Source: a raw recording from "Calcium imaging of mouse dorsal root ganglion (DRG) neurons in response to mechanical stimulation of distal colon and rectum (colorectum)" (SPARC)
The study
The authors remove mouse colorectum with its spinal nerves and DRGs (T12 to S1), keep them in 32–34°C Krebs solution, stimulate the colorectum mechanically and then chemically, and record which DRG neurons respond and where they lie.

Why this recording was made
It is one of many covering different ganglia, mice and stimuli; nobody chose it for what it shows. It is a T13 ganglion from a male, 18.7 weeks, zymosan group. VGLUT2 sensory neurons express GCaMP6f (brighter when calcium rises); widefield. The stimulus, read from the file name, is probably graded distension (15 to 60 mmHg); onset times are not recorded. Top: fluorescence as deposited, reduced in size. Bottom: the same field, aligned, showing each spot's rise over its baseline relative to its surroundings (black none, white 4%), lightly smoothed in space and time. It hides changes shared by the whole field; movement, focus shifts, debris or dust can also light it up. 175 frames, one in 12 of 2100, so brief events can be missed. No time stamps (complete recordings last about 30 to 35 s); scale not recorded.

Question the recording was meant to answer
Do any neurons in this ganglion change their calcium signal during colorectal stimulation, and if so which, when and where?

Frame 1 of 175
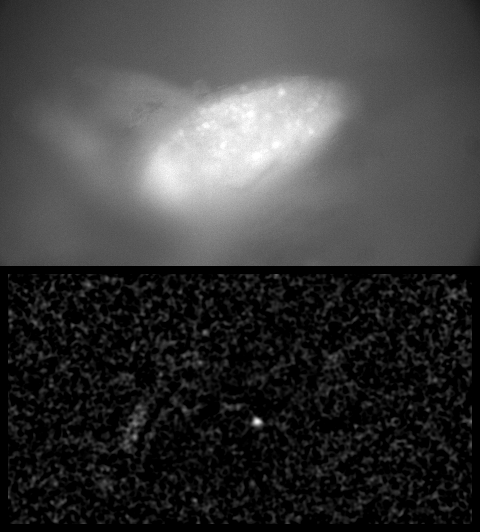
This T13 ganglion holds the cell bodies of sensory neurons whose peripheral axons run out through the spinal nerve, a few of them possibly to the colorectum, and whose central axons enter the spinal cord. When distension stretches the gut wall, mechanically gated channels depolarise the endings of colorectal afferents. If spikes invade the soma, voltage-gated calcium channels open and GCaMP6f brightens, so the recording asks which of the many VGLUT2 neurons belong to that pathway. Zymosan, known from other work to sensitise colorectal afferents, may have changed their thresholds.

The ganglion is an oval packed with GCaMP-expressing somata, the sharpest lying near the surface over diffuse light from deeper cells and axons. Resting brightness mixes expression level, depth and calcium, so a bright soma need not be active.

Most neurons sit at baseline, but one compact spot in the central-lower part of the ganglion is already well above its own baseline and coincides with a bright soma. This neuron probably has raised calcium as recording begins, from spontaneous firing or an earlier stimulus; with onset unknown, I cannot tie it to distension, and a local focus shift remains possible. The faint streak along the ganglion's blunt end follows the tissue edge, suggesting slight movement rather than firing.

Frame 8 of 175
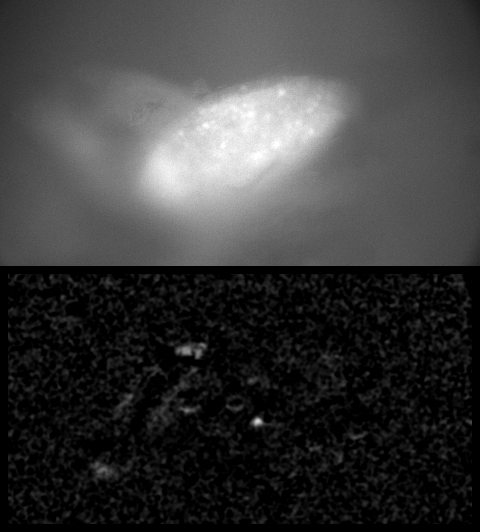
The same single neuron keeps its calcium above baseline, and no other soma convincingly joins it. Its compact signal stays on the same bright cell in every frame, fading only slightly, over roughly a second if this recording has the usual length. An isolated spike would probably have faded noticeably with GCaMP6f, so repeated firing or slow clearance of an earlier calcium load fits better, although a steady focus offset at this cell is not excluded. The absence of recruitment fits either no distension yet or few colorectal afferents in this ganglion.

The ganglion as a whole stays still. A patch brightens beside its upper border, at a small rounded piece of adjoining tissue, another lies beyond its blunt end, and the edge streak shifts and splits, so only the connective tissue and the blunt end are moving, locally and slightly. The thin arcs among the somata are edges of disc-shaped dust shadows in the optics, not cells, and report neither calcium nor cell movement. Nothing here links the local movement to gut distension.

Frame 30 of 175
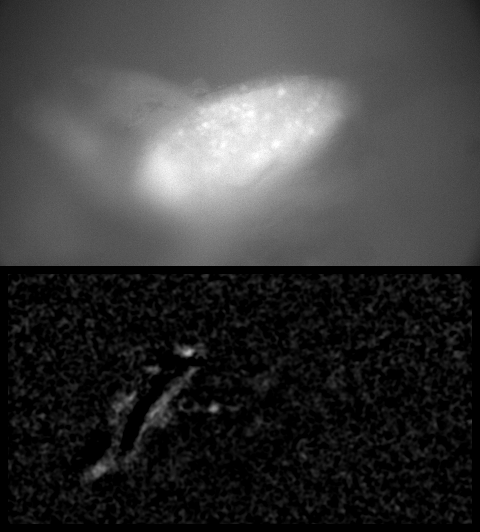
The first active neuron has let most of its calcium fall, and a second has begun to rise. The central-lower soma dims gradually to roughly a quarter of its starting signal by about frame 23, some three seconds after frame 8 if the recording has the usual length, and keeps a faint remainder. A smooth fall confined to one cell, while the ganglion lies still, fits firing that stopped or slowed, with pumps and mitochondria probably clearing the calcium. A steady focus offset is now less likely.

The second neuron, a small soma nearer the blunt end, climbs steeply between frames 26 and 29, reaching about three-quarters of its new level in half a second, as a spike burst would produce. Its rise comes before the ganglion moves: the tissue holds its position through frame 28 and starts to shift only at 29 and 30. Movement therefore cannot have created the rise. If that shift is the gut being distended, this neuron either fired ahead of the visible pull or fired on its own.

The blunt-end edge streak swaps sides around frame 15 while the somata stay put, so only that end was rocking. Two separate cells do not yet suggest a recruited colorectal population.

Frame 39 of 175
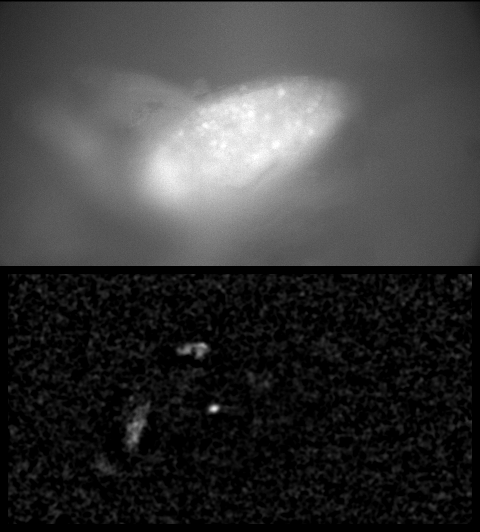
The second neuron is genuinely active: its calcium climbs on from frame 30, more slowly than at first, levels off by about frame 36 and is still at that plateau at 39, roughly a second and a half if the recording has the usual length. The signal stays compact on one small soma, about 6% brighter at its centre than before the rise. GCaMP6f would have begun to fade after a single spike, so this neuron is probably firing repeatedly, with calcium entry now balancing clearance.

Over the same frames the whole ganglion slides by about a fifth of a soma's width and then stays there, as if the attached nerve were pulled and held. A steady pull on the colorectum, such as a distension step, would do this, but bath flow or handling could too. The neuron's rise was already steep before the slide began, so the two are close in time without the movement being the source of the signal.

The edge streak collapses into a patch at the blunt end as that end settles. The first neuron keeps fading towards baseline and no others clearly join, so firing remains sparse.

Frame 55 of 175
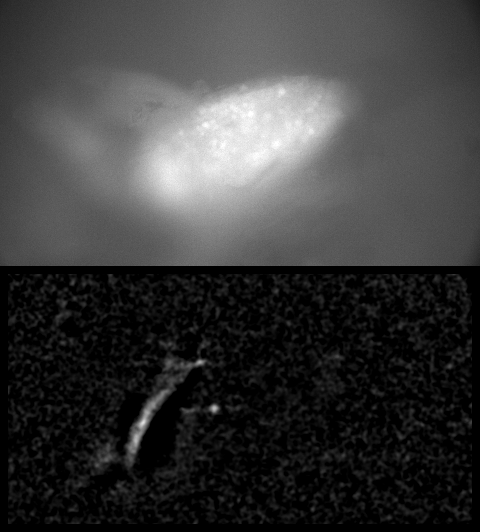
The second neuron holds its calcium up for the whole interval, about three seconds if the recording has the usual length, losing only about a tenth of its rise. A brief burst would probably have faded further by now. Continued firing, with calcium entry nearly matching extrusion, fits better, though slow clearance in this cell is possible. Slowly adapting colorectal afferents fire this way during held distension in other work, but one cell without a stimulus time cannot show that.

The ganglion stays at its displaced position until frame 53 and then springs back within about two frames, under half a second. A pull held for some four to five seconds and then let go is what a distension step would look like from here: related experiments used five-second steps (PMC6513768). As the nerve slackens, the blunt end lights a long streak along its margin, because it does not return together with the somata.

The neuron shows no matching jump, and its brightness now stands clear at nearly the position it had before the pull, which is the best evidence that its calcium rise does not depend on movement. The faint mark beside it is the edge of a dust shadow returning with the shift, so I would not count another responder. The first neuron remains quiet.

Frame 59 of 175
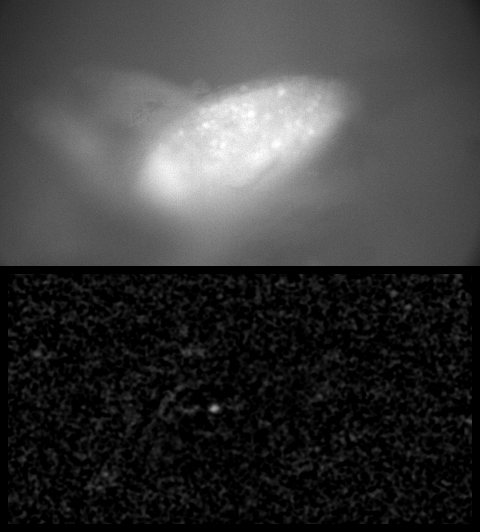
The second neuron begins to lower its calcium once the pull on the ganglion has been let go, but only slightly, from about nine-tenths to about four-fifths of its rise. Continued spiking that replaces part of the calcium being pumped out remains the likeliest explanation, with slow clearance still possible. The decline follows the release by a few tenths of a second, as a stretch-driven afferent's would, yet one cell and one release cannot establish that link.

The somata are already back near their original position throughout. The blunt-end streak nevertheless stays strong through frame 57, fades at 58 and is almost gone by 59, so that end and its connective tissue settle later than the rest, by under a second if the recording has the usual length. No soma lights up in the wake of the release, so slackening the nerve did not visibly excite neurons here.

The faint mark beside the active cell remains after the streak has gone because it is the edge of a dust shadow, not a neighbouring process.

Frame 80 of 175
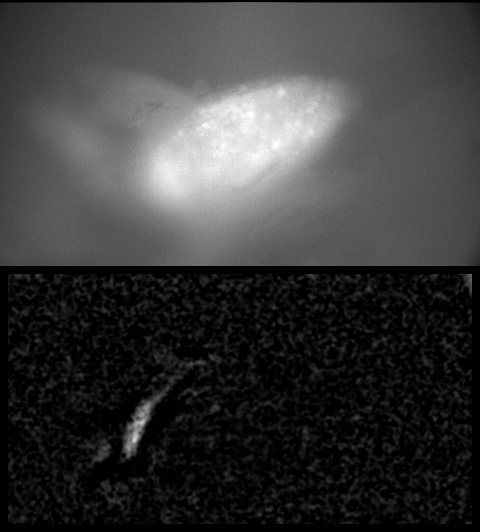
The second neuron is letting its calcium drain away slowly, but it is far from finished. Its soma weakens step by step through frames 66 to 75 and is faint at 80, yet it still holds about half of the rise it made after frame 25; the displayed reference level happens to lie near this halfway point, which hides what remains. A loss this slow, over roughly four seconds if the recording has the usual length, is much longer than GCaMP6f usually takes after a single spike, so firing probably continues at a reduced rate, though slow clearance alone could look similar.

From about frame 63 the whole ganglion is drawn away again, along the same direction as before but further, creeping to nearly a third of a soma's width by frame 80. A second, stronger held pull fits graded distension, though its pressure is not recorded. The neuron does not rise again with it: its decline may pause around 63 to 69 and then continues, so a stronger pull does not simply add firing.

The blunt end brightens strongly by frame 80 as it shifts relative to the somata. No new soma lights up; the two active cells have been active one after the other, not together.

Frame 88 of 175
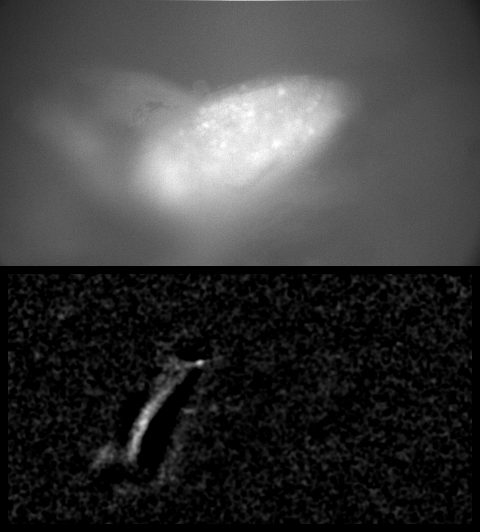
The second neuron still holds about half of its calcium rise and has stopped losing it, although at the displayed reference level its soma now looks hardly different from background. A level that stays steady over about a second and a half, if the recording has the usual length, means that entry and extrusion are balanced again, probably because the cell keeps firing slowly. The first neuron has not fired again, and no other soma shows a compact, lasting rise.

The ganglion stays drawn out until frame 85 and is let go by 87, springing back almost to its starting place in under half a second. It had been held for about as long as the first time, some four to five seconds, which makes a timed stimulus to the gut more likely than chance tugging. The blunt-end streak eases around frame 85 and then lengthens along the margin by 87 and 88, so it marks that end lagging behind the release rather than a new pull.

The small bright point at the streak's tip sits where the ganglion meets the adjoining tissue, against a dark gap, so I read it as a shifted edge rather than a neuron. Neither the hold nor the release recruits a visible neuron, though a weak responder inside the dark band along the blunt end could be masked.

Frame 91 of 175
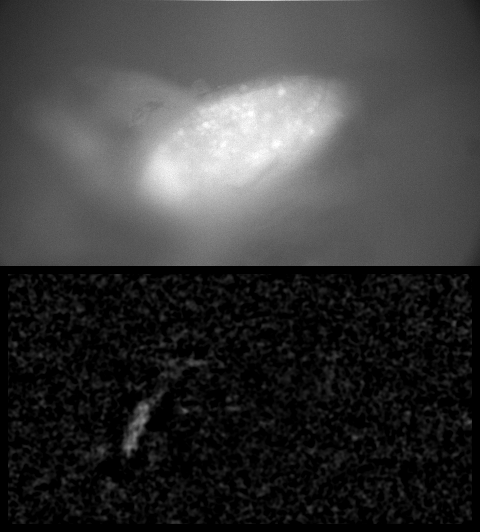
The ganglion's somata are already back near rest, and only its blunt end is still settling; its neurons do not respond. The blunt-end streak holds through frame 89, then shortens and dims by 90 and 91, about half a second in all if the recording has the usual length, while the dark band beside it shrinks. The stretched nerve and connective tissue at that end probably recover more slowly than the compact body of cells.

The bright point at the junction with the adjoining tissue fades along with the streak, which supports reading it as a shifted edge rather than a calcium transient. As the dark band recedes, no lasting responder emerges from beneath it; only a tiny speck remains at its inner side, no stronger than the flicker nearby.

The second neuron keeps its calcium at about half of its earlier rise, unchanged by the release, which again fits continued slow firing or very slow clearance. The first neuron stays quiet, so slackening the nerve excites no detectable soma.

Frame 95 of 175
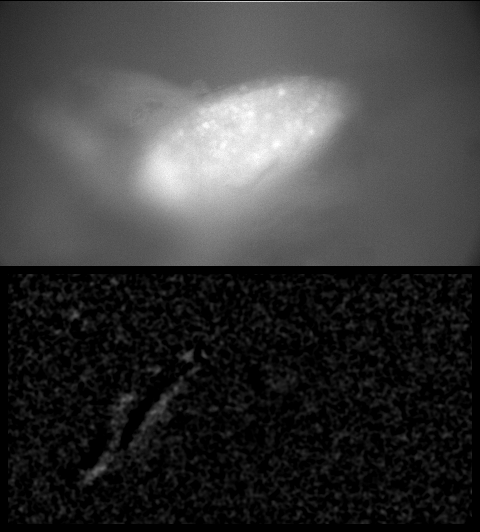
The ganglion starts to be drawn away a third time, while its neurons do not visibly change. The blunt-end streak holds through frame 93 and almost vanishes at 94 as that end finishes settling; at 95 the whole ganglion begins to slide, and two bands with a dark gap appear along the blunt end. The same paired bands accompanied the two earlier onsets, whereas the single long streak followed the releases. The onset comes about 32 frames after the second, much as the second followed the first, roughly six seconds each if the recording has the usual length. Such regular spacing suggests a programmed stimulus rather than handling.

The second neuron holds its calcium at about half of its earlier rise, and the first stays at baseline. At 95 a dim, diffuse glow appears toward the opposite end. It is broader than one cell and arrives with the shift, so it is probably tilt or defocus; a deep, blurred neuron would have to outlast the movement to count.

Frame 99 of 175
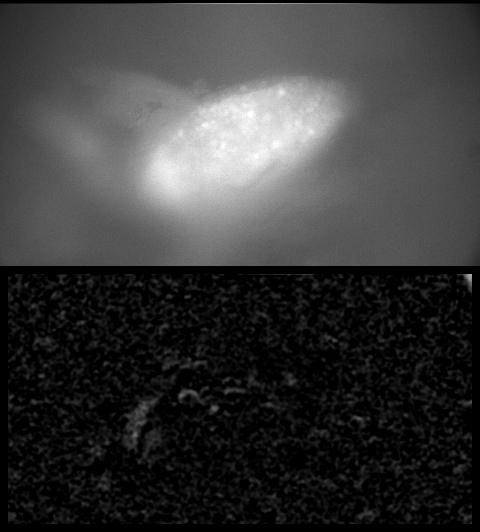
The second neuron goes on holding about half of its calcium rise while the ganglion is pulled; there is no clear sign that it fires harder. A compact spot stands out at its soma from frame 96, but its calcium is little different from the level it has kept since about frame 80, so the spot is mostly the earlier response crossing the displayed reference. A slight increase as the pull begins cannot be excluded, though it would be no larger than changes seen at places without a responding cell.

The ganglion is drawn out quickly, mostly between frames 95 and 98, to nearly 0.4 of a soma's width, further than in the first two pulls. A third step that is stronger again is what rising distension pressures would produce. The paired bands at its blunt end peak at frame 96 and nearly fade by 98, then give way to a patch along the margin as that end settles. The clear arcs by 99 are the edges of dust shadows, displaced because the image follows the tissue.

The diffuse glow toward the opposite end breaks up, supporting tilt rather than a deep neuron; the faint mark left there is too weak to count. The first neuron stays quiet, so even this stronger pull recruits no visible cell.

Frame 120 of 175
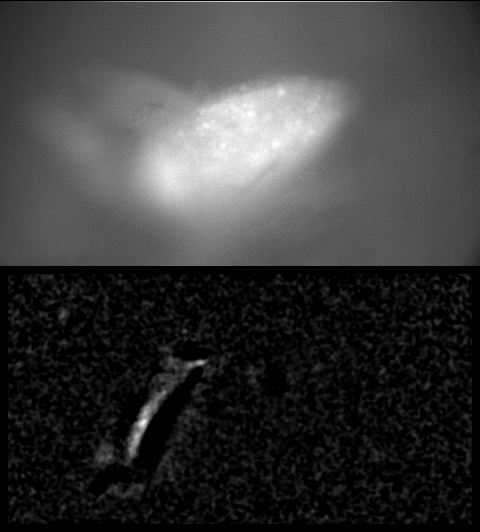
The second neuron at last gives up most of its calcium. It holds about half of its earlier rise until about frame 108, then falls to about a fifth by 120, roughly two seconds if the recording has the usual length. The fall takes place while the ganglion is still held in its displaced position, so it is not a result of the release. A cell that stops firing during a sustained pull has either adapted or was never driven by that pull; pumps and mitochondria would then clear the remaining calcium.

The ganglion stays drawn out, creeping to about half a soma's width, until frame 118. By 120 it has sprung most of the way back, and the strong margin streak, dark band and bright junction point appear, as they did after the second release. They mark the blunt end lagging behind the recoil, not a new pull.

The arcs persist through frame 117 and vanish with the recoil because dust shadows return to their usual place. No other soma brightens lastingly, and the first neuron stays quiet, so neither the hold nor the release recruits a visible cell.

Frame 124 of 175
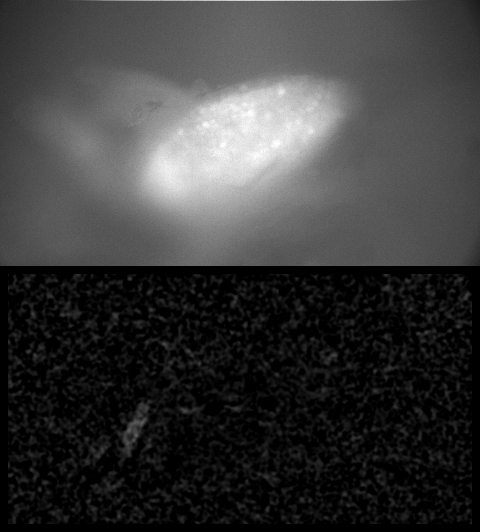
The ganglion has already recoiled from the third pull, and its blunt end now catches up while no neuron fires visibly. The margin streak peaks at frame 121, weakens at 122 and is almost gone by 123, under half a second if the recording has the usual length. The dark band and the bright junction point go with it, as expected of a displaced edge. The somata move little over these frames and lie slightly short of their original place, so the nerve and connective tissue have not fully slackened; the dim patch left at the blunt end at 124 fits this.

The second neuron keeps only about a fifth of its earlier calcium rise, changing little through the settling, so the release did not make it fire. The thin arcs that faintly return beside it are the edges of dust shadows. The first neuron also stays quiet. A strong burst during the recoil should still have left raised calcium in some soma, though a brief, weak transient could have cleared unseen.

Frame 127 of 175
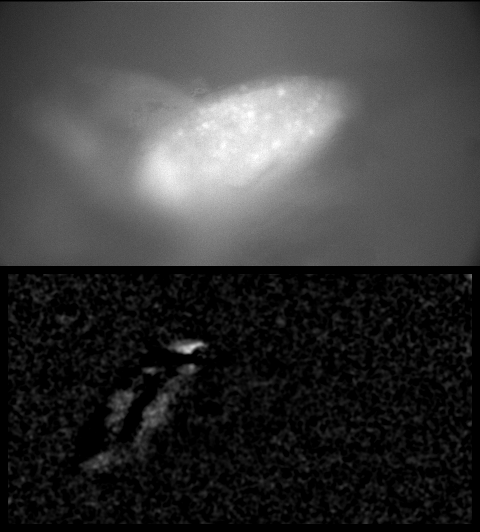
The ganglion starts to be pulled a fourth time, and none of its neurons responds visibly yet. The patch at the blunt end strengthens at frame 125 before fading at 126, so that end was still settling. At 127 the whole ganglion begins to move, and paired bands with dark gaps appear along the blunt end, as at the earlier onsets. This onset again comes about 32 frames after the last. Four evenly spaced pulls match the four pressures of graded distension used in related work (15, 30, 45 and 60 mmHg, five seconds each; PMC6513768), so the movement is probably the gut's distension transmitted through the nerve.

The brightest new signal lies at the upper junction with the adjoining tissue. It is elongated, sits against a dark gap and arrives as that tissue moves, so it is probably connective tissue shifting rather than a neuron firing.

The second neuron is now close to the level it had before its first rise, so it meets this pull with nearly all of its calcium cleared. The first neuron stays quiet.

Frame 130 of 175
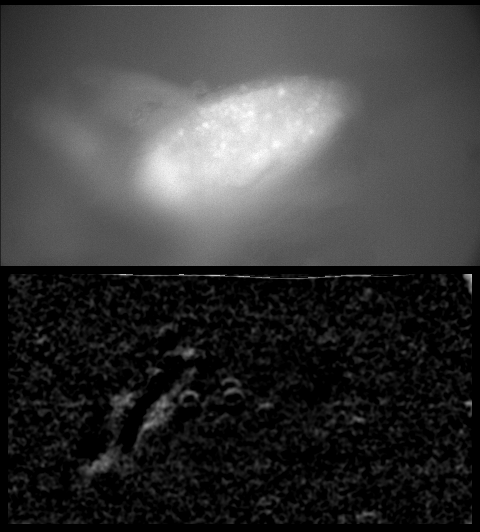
The ganglion is drawn out faster and further than in any earlier pull, by more than half a soma's width between frames 127 and 130, about half a second if the recording has the usual length. A fourth and largest step fits the highest distension pressure, though pressure was not recorded. The bands along the blunt end persist, with the outer one weakening, as that end settles more slowly than the somata. The junction signal peaks at frame 128 and fades by 130, which supports connective tissue moving rather than a calcium transient.

The second neuron stays near its starting level through frame 129 and is higher at 130, a few tenths of a second after the pull began. That could be the first spikes of a new response, but it is a single frame, and dust shadows near the cell shift at the same moment; it must keep climbing to count. It lies below the displayed reference, so no spot is visible.

The thin arcs that return at frame 128 and sharpen by 130 are the edges of those dust shadows, all displaced together because the image follows the tissue. The first neuron stays quiet.

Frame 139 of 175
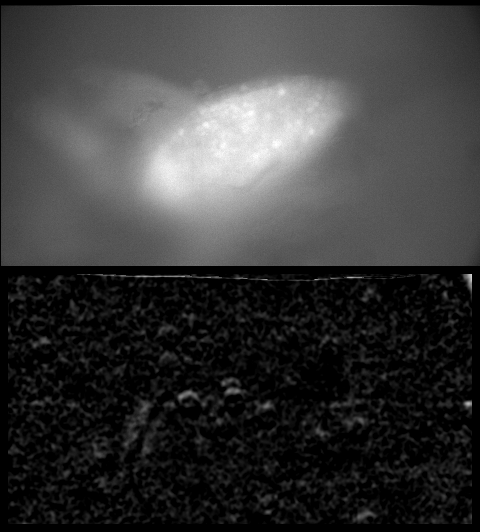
The second neuron is raising its calcium again while the ganglion is held in its most displaced position. From near its starting level at frame 129 it climbs to nearly half of its first rise by 139, roughly two seconds if the recording has the usual length. The climb is slower than the first one, as weak repeated firing would produce. It stays inconspicuous because the displayed reference lies about halfway up this cell's range. It begins a few tenths of a second after the strongest pull, as a response to it would, but the cell showed no clear new rise with the two pulls before it.

The ganglion does not return. It creeps slightly further out, to about seven-tenths of a soma's width from its original place, as nerve and connective tissue would under a steady load. The outer band and lower patch at the blunt end largely go by frame 135 and the inner band fades to two faint lines by 139, because that end is settling into the new position. The upper junction signal brightens at 133 and then vanishes, as the adjoining tissue settles too.

The clear arcs with dark undersides are displaced dust shadows, not somata. The first neuron stays quiet.

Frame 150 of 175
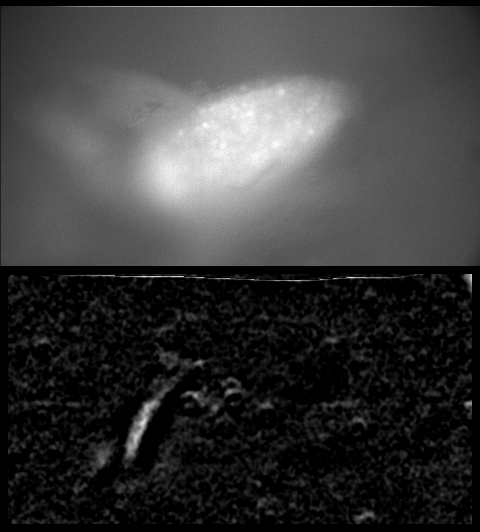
The second neuron levels off in its second response, holding about half to three-fifths of the calcium it gained in the first, while the ganglion stays pulled. The plateau lasts about two seconds if the recording has the usual length, so the cell is probably firing repeatedly at a low rate, with slow clearance the alternative. The faint mark that appears between the arcs at frame 143 and returns at 150 lies at this soma and fits the raised level; it flickers because that level sits close to the displayed reference.

The somata hardly move, so the ganglion is not being pulled afresh: it rests at its greatest displacement. Only the blunt end shifts, its streak growing through frames 141 and 143, nearly collapsing at 145, then rebuilding and brightening by 148 and 150. Local slipping or flexing of the nerve and connective tissue under the steady load would do this.

The arcs beside the neuron are edges of dust shadows and barely change, as expected while the tissue stays in place. The first neuron stays quiet, and no other soma joins.

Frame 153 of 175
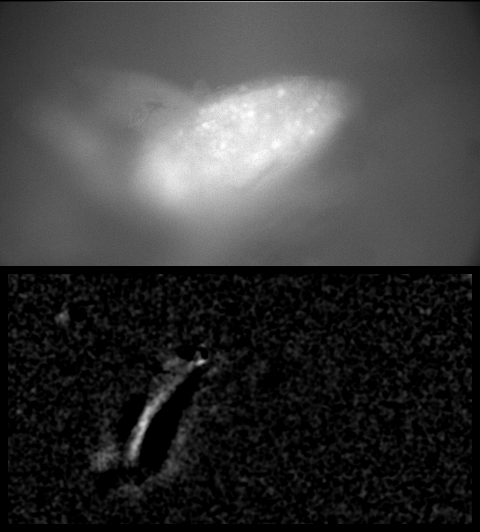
The ganglion is let go from its strongest pull. The somata start back at frame 151 and have covered most of the distance by 153, in about half a second if the recording has the usual length. The margin streak extends to the upper junction, the dark band behind it widens, and the bright junction point sits against a dark gap: the pattern that followed the earlier releases, as the blunt end lags behind the recoil. The pull had lasted about as long as the others, some four to five seconds, which again fits a timed distension step.

The second neuron keeps about half of its first calcium rise through the release. The faint mark at its soma is lost for a moment as the image shifts, but its calcium has not dropped, so displacement does not explain its raised level. Firing has not visibly stopped with the stimulus, or the calcium is slow to clear. The arcs around it vanish because dust shadows return towards their usual place. The first neuron stays quiet, and no other soma brightens.

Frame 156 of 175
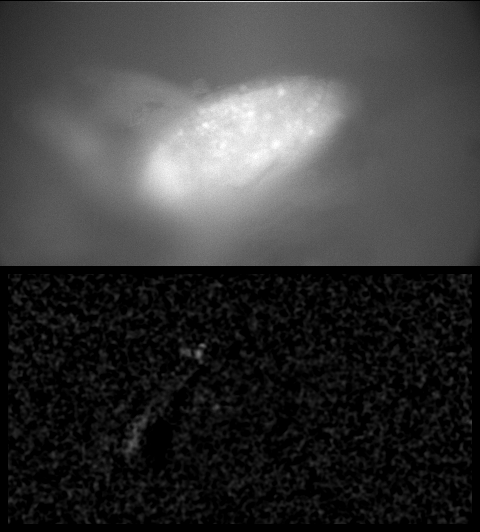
The ganglion completes its recoil, and the second neuron still carries its renewed calcium rise. The somata are nearly home and only creep a little further, while the margin streak, still strong at frame 154, weakens at 155 and has mostly collapsed by 156, so the blunt end catches up in about a fifth of a second if the recording has the usual length. The dark band shrinks and the glow in the adjoining tissue disappears, as elastic recoil of the nerve and connective tissue would produce. The junction signal fades less completely, probably because small strands there have not fully resettled.

The faint compact spot at 154, clearest at 155, lies on the second neuron. It is no movement artefact: at almost this same position, just before the last pull, the cell held only about a fifth of its first rise, and now it holds about half. It therefore probably fired during the pull, with calcium not yet cleared. Its weakening by 156 is within the frame-to-frame flicker. The first neuron stays quiet.

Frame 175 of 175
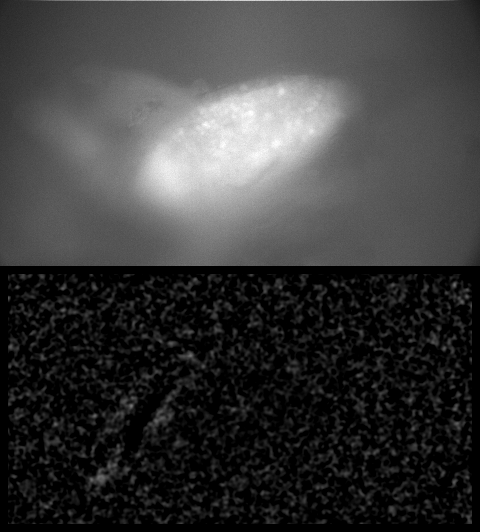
The recording ends with the second neuron clearing its renewed calcium rise. It holds about half of its first rise until roughly frame 165 and falls to about a third by the last frames, over some two seconds if the recording has the usual length. Firing has probably stopped or slowed, and clearance is unfinished when the record ends. The faint spot at 159 is this cell, joined by thin arcs that are edges of dust shadows; by 162 the spot drops below the displayed reference.

The ganglion is no longer swinging as a whole. It creeps back slowly and stays slightly short of where it began, as viscous nerve and connective tissue would after the largest pull. Only the blunt end still shifts, its streak rebuilding by 159, nearly disappearing at 165 and giving way to paired bands at 169 that weaken by 175. The coarser flicker at 175 extends outside the tissue and is not firing.

Overall, one neuron was already active and fell quiet before the first pull, so distension did not start it. The other rose just before the first of four growing pulls and again after the onset of the fourth, without a clear rise at the second or third. So few active cells may mean few colorectal afferents here, and neither can be firmly assigned to distension.

